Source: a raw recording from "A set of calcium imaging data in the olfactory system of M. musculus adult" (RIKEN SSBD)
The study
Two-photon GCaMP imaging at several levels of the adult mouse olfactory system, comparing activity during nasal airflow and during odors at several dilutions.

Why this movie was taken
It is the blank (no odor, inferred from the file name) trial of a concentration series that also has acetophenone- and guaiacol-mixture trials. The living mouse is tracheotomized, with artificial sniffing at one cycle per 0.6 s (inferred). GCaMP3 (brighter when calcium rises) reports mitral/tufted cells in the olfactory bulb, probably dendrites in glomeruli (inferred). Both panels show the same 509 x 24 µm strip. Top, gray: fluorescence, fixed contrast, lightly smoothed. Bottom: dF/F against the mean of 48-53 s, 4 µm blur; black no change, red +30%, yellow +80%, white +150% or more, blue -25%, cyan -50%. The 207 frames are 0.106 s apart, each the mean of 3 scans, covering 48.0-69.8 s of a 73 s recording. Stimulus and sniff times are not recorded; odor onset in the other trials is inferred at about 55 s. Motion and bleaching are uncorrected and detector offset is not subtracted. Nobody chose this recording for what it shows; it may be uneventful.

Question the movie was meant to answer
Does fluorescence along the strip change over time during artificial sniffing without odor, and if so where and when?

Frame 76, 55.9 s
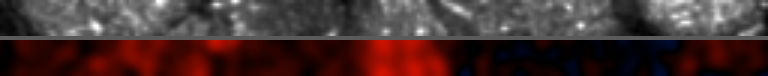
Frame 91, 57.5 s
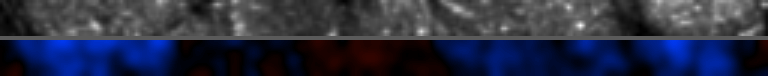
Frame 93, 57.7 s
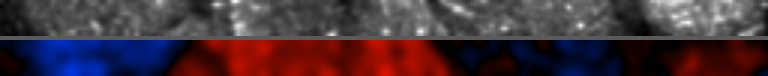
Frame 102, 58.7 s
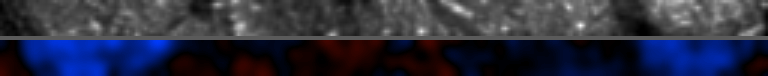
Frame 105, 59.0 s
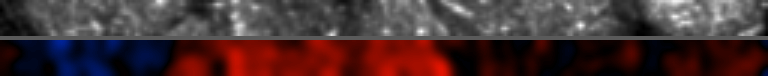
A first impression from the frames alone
The blank may contain two hidden stimuli: a brief flow transient and a slower trace-odor component. Seen: the territories follow different courses. The end one gives single-sniff pulses at the edges of the window. The middle is raised from its first crest at 55.4 s through 61.3 s, with crests of about +17-25%. The darker one joins about two sniffs later (56.6 s) and drops out one sniff earlier (after 60.8 s). One uniform stimulus with one time course does not readily give immediate, delayed and edge-only responses. Inference: valve pressure could drive the end territory, while a slowly arriving residual odor or changed flow drives the pair. According to the notes the darker territory responds early and strongly to odor, so its late, weak drive here is what a trace concentration could produce. Different thresholds for a single flow change are an alternative.

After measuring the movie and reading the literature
Blank trial carries a six-second switching event
In one no-odor control recording, three neighbouring patches of a mouse's smell centre react differently to a six-second event timed like the odor deliveries of the other trials; one change in the air stream is enough to explain this, although whether it was flow or a faint smell was never measured.

What cannot be settled comes first. The cause was not measured: there is no flow or vapour trace, and only one blank is available. Everything below describes one trial in one strip, and cannot separate flow from a faint smell in the same switched air.

The first reader's description holds. From about 55.1 to 61.2 s, 3 of 5 patches depart from their sniff rhythm. The end patch flashes at the start (+57%) and end (+44%). The middle patch is up at once (+27%), stays up for 11 of 11 sniffs at 5-11 baseline SD, then drops. The darker patch rises from the third sniff and has fallen back by the eleventh. That course appears in all four of its sub-columns and survives another baseline and detrending, but no single sniff exceeds 1.7 SD and bursts outside the window come close in size (12.1 against 12.9%). Its elevation as a run is unusual; its exact delay is insecure. Motion, saturation, averaging and excerpting do not produce these courses.

The event belongs to the delivery system's timetable: onset rises and offset pulses of the end patch occur in 4 of 4 odor movies as well. So the proposed valve-linked transient is supported in timing, not in cause.

A second, slow odor is not required. The middle patch does not build up, and the darker patch, which leads in the first sniff of 4 of 4 odor trials, is flat in the blank's first two sniffs. A scaled odor response explains at most 31% of the blank pattern, an immediate step in the middle patch alone 67%.

Several results go the other way. The scaled fit improves as guaiacol is diluted (6, 18, 31%). The far patch's silence speaks only against guaiacol. The darker patch retains signal after odor in just 2 of 4 trials, so its absence after the blank says little. Dose-dependent delay exists in one patch (R4). Inhibition of the darker patch by the end patch looked plausible (rho -0.63) but vanishes without the edge sniffs (-0.26). I therefore put a single switched stimulus at 0.65 and the two-stimulus reading at 0.2.

The inference from different time courses to different stimuli is not compelling: one odor gives facilitating, adapting and suppressive courses in different glomeruli (PMC8059884), and odorless airflow changes bulb output in some cells (PMC3027679). The last is the nearest paper I opened; what remains new is three courses side by side in one blank window. The probable parent paper could not be opened, so it may already show this. The practical lesson, for this one blank, is that it carries a delivery-timed signal and should not be treated as silence.

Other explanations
1. Smell switched with the blank's air (solvent, tubing, residue), immediate rather than slow (0.25, inside the single-event claim). For: points a, b, d above. Against: DARK silent in the first two sniffs though it leads in 4 of 4 odor trials.

2. Two stimuli as proposed, flow for END plus slow odor for the pair (0.2). For: DARK's gradual rise; R4 shows slow recruitment at guaiacol 1:2700 (crests -6, 12, 31, 46, 50, 59%) but is fast at 1:300 (2, 100%), so delays do shorten with dose in 1 of 5 territories. Against: MID is full-size on sniff 1 and ends with the window; DARK itself shows no delay in any of 4 odor trials, so its delay-dose relation is untested below 1:2700.

3. END inhibits DARK at the edges, causing the late start and early stop (0.1). For: rho -0.63 over 11 window sniffs, p 0.039. Against: without the three edge sniffs rho is -0.26, p 0.53; baseline -0.18, p 0.20; DARK also dips at 59.6 s with END quiet. Support is weak.

4. DARK's rise is spontaneous bursting that happened to fall in the window (0.2 for DARK alone). For: baseline and flank peaks nearly as large. Against: length of the run. Cannot explain END or MID.

5. Motion, bleaching, display (<0.02): checks.

Rivals 3 and 4 concern DARK alone and are not exclusive of the single event.

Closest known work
Nearest opened: PMC3027679. Same: in tracheotomized rats, deodorized airflow and its rate change mitral/tufted activity in some cells. Differs: single units, no glomerular strip, no on/off, step and delayed courses side by side.

PMC13116878 (opened): discussion cites airflow responses in about 50% of glomeruli (sensory axons), with 80% for mitral dendrites. Same: glomerulus-specific airflow drive. Differs: no switching event in a blank.

PMC8059884 (opened): facilitating, adapting and suppressive courses over successive inhalations. Same: diverse courses to one stimulus. Differs: real odors.

PMC6597857 (opened): clean-air responses in 9.5% of superficial tufted and 0% of mitral cells; post-odor transients attributed to incomplete clearance. Differs: no valve window.

PMC3578271 (opened): OFF responses to odor offset in juxtaglomerular cells. PMC9352350 (opened): blank and solvent controls, washing against inter-trial contamination. PMC12506969: abstract only, airflow discrimination through the bulb. Grosmaitre 2007, Connelly 2015: citations only.

Left as new: three different courses within one blank window, in one trial.

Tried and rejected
Came out against my reading or gave nothing: the lingering-odor tail as evidence against trace odor (2 of 4 trials only). END-DARK inhibition (rho -0.26 without the edge sniffs). R5 silence as a general argument (fails for acetophenone). Scaled-odor fit rises with dilution, partly favouring a trace. Sniff phase: drifts equally in non-responding R5, no use. First-sniff pattern correlation (-0.06 to 0.19) is dominated by END, and later correlations are not odor-specific.

Method problems: automatic offset detection failed for Acp100 (60.80 s, -15.9 points); replaced by fixed sniff windows, which show +9.1 points. In a check the fixed 55.0 s grid mis-binned Gua900, whose onset is 0.35 s later; corrected in checks. Odor movies are displaced 10-12 px and regions were shifted. Spillover from MID into DARK rejected: DARK sniff means 2 and 1% while MID is 15 and 14%.

